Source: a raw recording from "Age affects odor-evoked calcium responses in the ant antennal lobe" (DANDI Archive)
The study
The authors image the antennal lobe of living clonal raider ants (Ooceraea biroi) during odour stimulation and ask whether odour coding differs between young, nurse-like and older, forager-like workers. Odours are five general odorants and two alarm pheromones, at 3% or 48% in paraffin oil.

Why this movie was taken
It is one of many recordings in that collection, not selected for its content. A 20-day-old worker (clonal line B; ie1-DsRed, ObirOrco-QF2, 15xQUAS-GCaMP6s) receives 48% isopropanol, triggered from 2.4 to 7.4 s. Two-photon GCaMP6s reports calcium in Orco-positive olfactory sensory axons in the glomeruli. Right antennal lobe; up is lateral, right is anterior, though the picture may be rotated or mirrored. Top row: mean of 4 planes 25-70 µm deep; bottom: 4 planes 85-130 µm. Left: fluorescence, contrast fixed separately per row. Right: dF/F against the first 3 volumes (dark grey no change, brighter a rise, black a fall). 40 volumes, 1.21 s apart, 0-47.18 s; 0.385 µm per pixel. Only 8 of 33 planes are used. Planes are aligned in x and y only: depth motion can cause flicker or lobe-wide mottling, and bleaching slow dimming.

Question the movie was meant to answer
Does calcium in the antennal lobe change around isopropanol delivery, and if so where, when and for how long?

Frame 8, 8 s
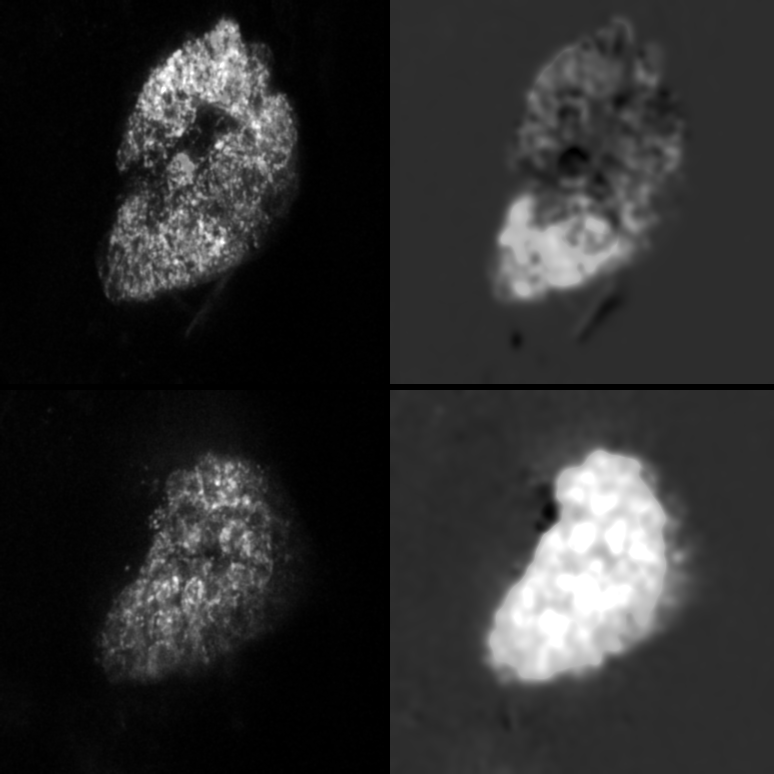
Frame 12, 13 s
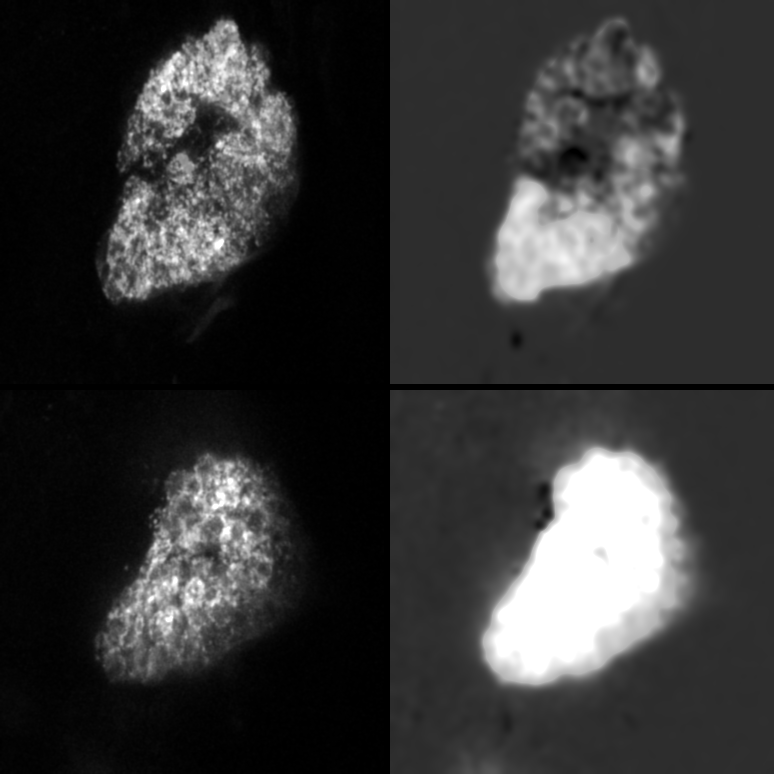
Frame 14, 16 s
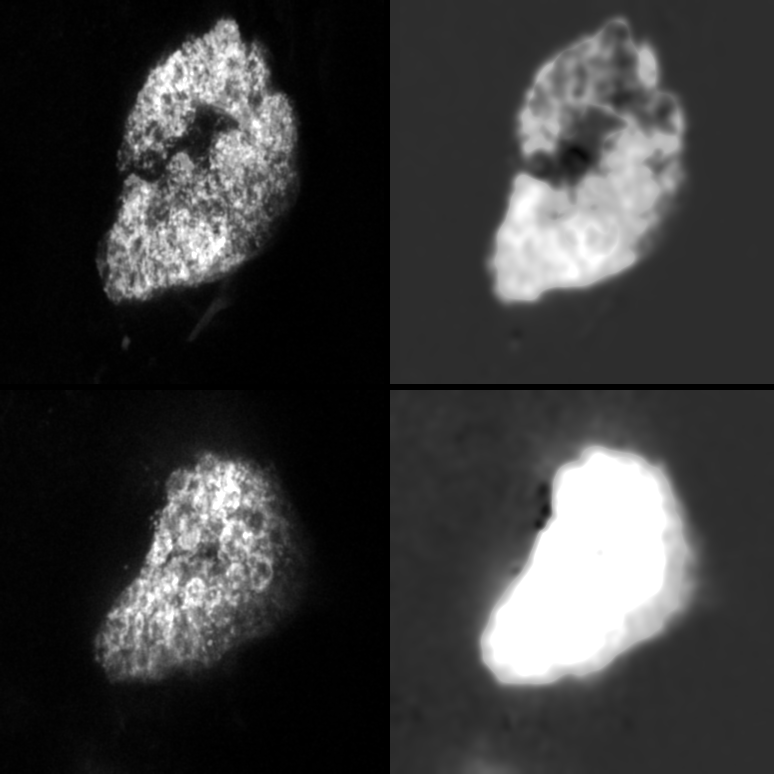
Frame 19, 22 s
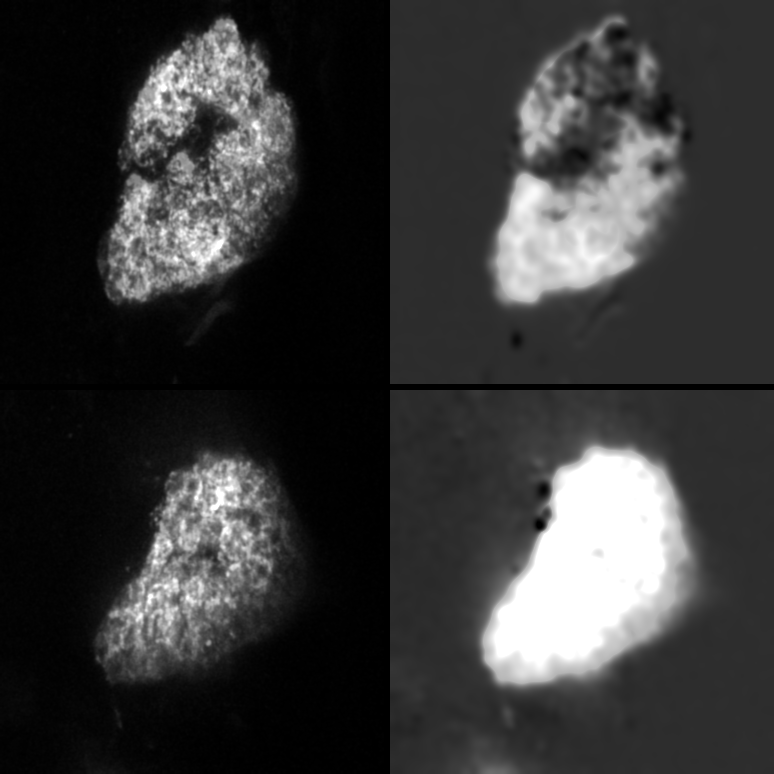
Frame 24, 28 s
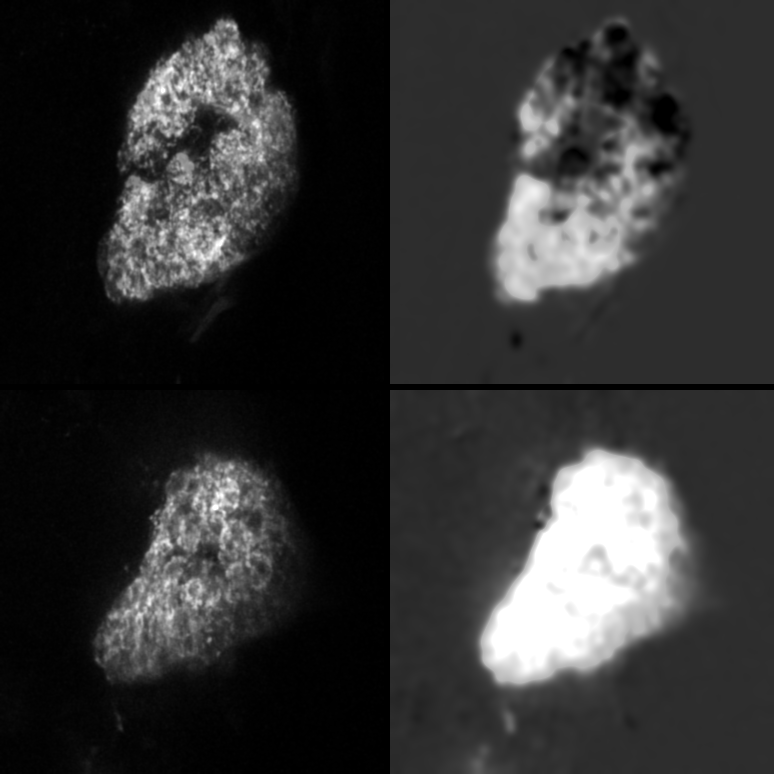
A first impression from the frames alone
Sensory calcium stays raised for almost 40 s after a 5 s odour pulse. Deep fluorescence peaks near 15.7 s and is still about twice rest at 47 s, far beyond GCaMP6s decay. The same ant's other isopropanol trial was much weaker and recovered by about 40 s, according to the summary. Residual vapour is the simplest explanation, but lasting terminal depolarisation, impaired calcium extrusion or a solvent effect on axons at 48% would also fit.

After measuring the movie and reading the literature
Slow-fading smell response, as in other ants
After a five-second puff of strong isopropanol, smell-sensing nerve endings in one ant's brain stayed bright to the end of a 47-second film, but all three other isopropanol films also fade slowly, one of them almost as slowly, so what stands out is the size of this response and a late second surge.

The tests that would decide the cause, odour concentration at the antenna, receptor spikes and depth tracking, cannot be run on these films. What follows is seen unless marked inferred.

The sensory axons in this ant's antennal lobe do stay bright to the end of the film. The deep glomeruli start to rise at about 5 s, peak at 15.7 s at 5.3 times above rest, and are still 2.2 times rest at 47 s, whichever mask is used. Bleaching hides part of the tail. Drift, clipping and background do not account for it. Averaging four planes and sampling 8 of 33 blurs glomeruli and hides depth motion, but would hardly create a sixfold rise with a smooth fall. The observation is confirmed.

Its meaning is more ordinary than suggested. All three other isopropanol movies outlast the trigger by many seconds, with deep half-widths of 15-25 s. Only one of the three matches the main movie's duration (25.2 against 25.8 s), and only after a bleaching correction borrowed from the main ant; uncorrected, the main tail is longest, 23.6 s against 20.1, 14.9 and 15.0 s. That matching ant has similar decay constants and a peak nearly five times smaller. One ethylpyrazine glomerulus in an older ant also stays up to 47 s, so a long tail needs neither mass activation nor isopropanol. GCaMP6s alone is too fast (established knowledge). Inferred: a sensory drive outlasting the valve, either lingering vapour or slow ending of receptor activity. Impaired calcium extrusion or solvent harm is less likely, not excluded.

What stands out is size, and a detail the first reader missed. The rise slows near 11-12 s and then surges to 15.7 s, 5-8 s after the trigger ended, adding 38% of the deep peak and 54% of the superficial one; the other three movies fall over those frames. It is not a uniform gain step and no convincing front was found. But an object outside the lobe brightened at the same frames, as it did at other times, so movement, late odour and a network event all remain possible, from one trial in four.

The source paper reports that 48% isopropanol and 3-hexanone activate much of the lobe in young ants, and Figure 4 probably plots isopropanol time courses in six glomeruli; I found no description there of lobe-wide persistence or the surge. In flies, sensory neurons firing for minutes after a half-second pulse are known for particular odorant-receptor pairs, and prolonged axonal calcium is a recognised class. This is a large new case of a known kind; the earlier ant imaging paper could not be checked.

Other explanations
1) Indicator decay alone: 0.02. GCaMP6s falls in a few seconds (established knowledge) against time constants near 20 s; the signal is still rising 8 s after the trigger ends, and there is no plateau.
2) Late extra odour, airflow change or antennal movement giving the surge on top of the ordinary slow tail: about 0.4 as the cause of the surge. For: both rows, outside the trigger; an object outside the lobe changed at the same frames. Against: that object flickers throughout; antenna and airflow are not filmed.
3) Depth motion: about 0.03 for the tail, about 0.15 as the main cause of the surge. For: the same flicker and modest dips in fine-structure agreement. Against: signal gained in both depth ranges and fell smoothly afterwards.
4) Terminal or network event (spreading depolarisation, potassium build-up, coupling between sensory neurons) giving the surge and prolonging the response: about 0.1. For: lobe-wide, strong in superficial areas. Against: plane fits of half-rise times R2 0.09 and 0.22, no better than in other trials; 1 of 4 isopropanol movies.
5) Impaired calcium extrusion or solvent harm: about 0.08. For: longest uncorrected tail goes with the largest peak. Against: signal recovers, with time constants near those of a weaker trial in another ant.
6) Bleaching, clipping, x-y drift as cause of the tail: about 0.01; bleaching works the other way.
7) Trial order or ant state: untestable; session name gives t154 for the main movie only.

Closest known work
Nearest, PMC11265976 (opened): same recordings; reports breadth and the age effect, and one odour-specific slow decline. Left as new: lobe-wide isopropanol persistence (4 of 4 movies seen) and one late surge (1 of 4), neither explained.
PMC4735300 (opened passages): fly Or42b neurons fire for minutes after a 0.5 s pulse of methyl 2-propenoate, while equally strong activators end in 2-6 s. Same: sensory response far outlasting the pulse. Differs: spikes, particular odorant-receptor pairs.
PMC5960692 (opened passages): fly sensory-axon calcium classed as on, off or prolonged with nearly rectangular PID-checked pulses; most positive responses reached baseline within a 20 s recording. Same: axonal calcium, alcohols included. Differs: much weaker dilutions, shorter tails.
PMC6581506 (opened passages): calcium in fly sensory terminals is sustained over minutes of stimulation although firing adapts. Differs: during, not after, stimulation.
The 2023 ant imaging paper cited as reference 18 was not checked: PMC10334690, an id I guessed, is not in the open collection and a title search did not find it. PMC13733831 opened, about 2,000 characters, no match.

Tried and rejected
Display saturation as the cause (raw panels used instead). Bleaching and x-y drift as the cause. Mask choice as the cause: three thresholds agree. A spreading front: low R2 in almost all maps; a deep-row apparent speed of 19 um/s is not trusted at 1.2 s sampling. A 'last on, first off' sensitivity ladder: rise and fall times are positively related or unrelated (main 0.155 superficial, 0.296 deep; other movies 0.25-0.83), the wrong sign. rec_16036837 decay constants discarded for a motion dip near 22-23 s; several ethylpyrazine 'peaks' at 21.8 s discarded as frame-wide flicker. An object outside the lobe as a depth landmark: too unstable to decide. Dark-gap area not used, since its threshold moves with brightness.

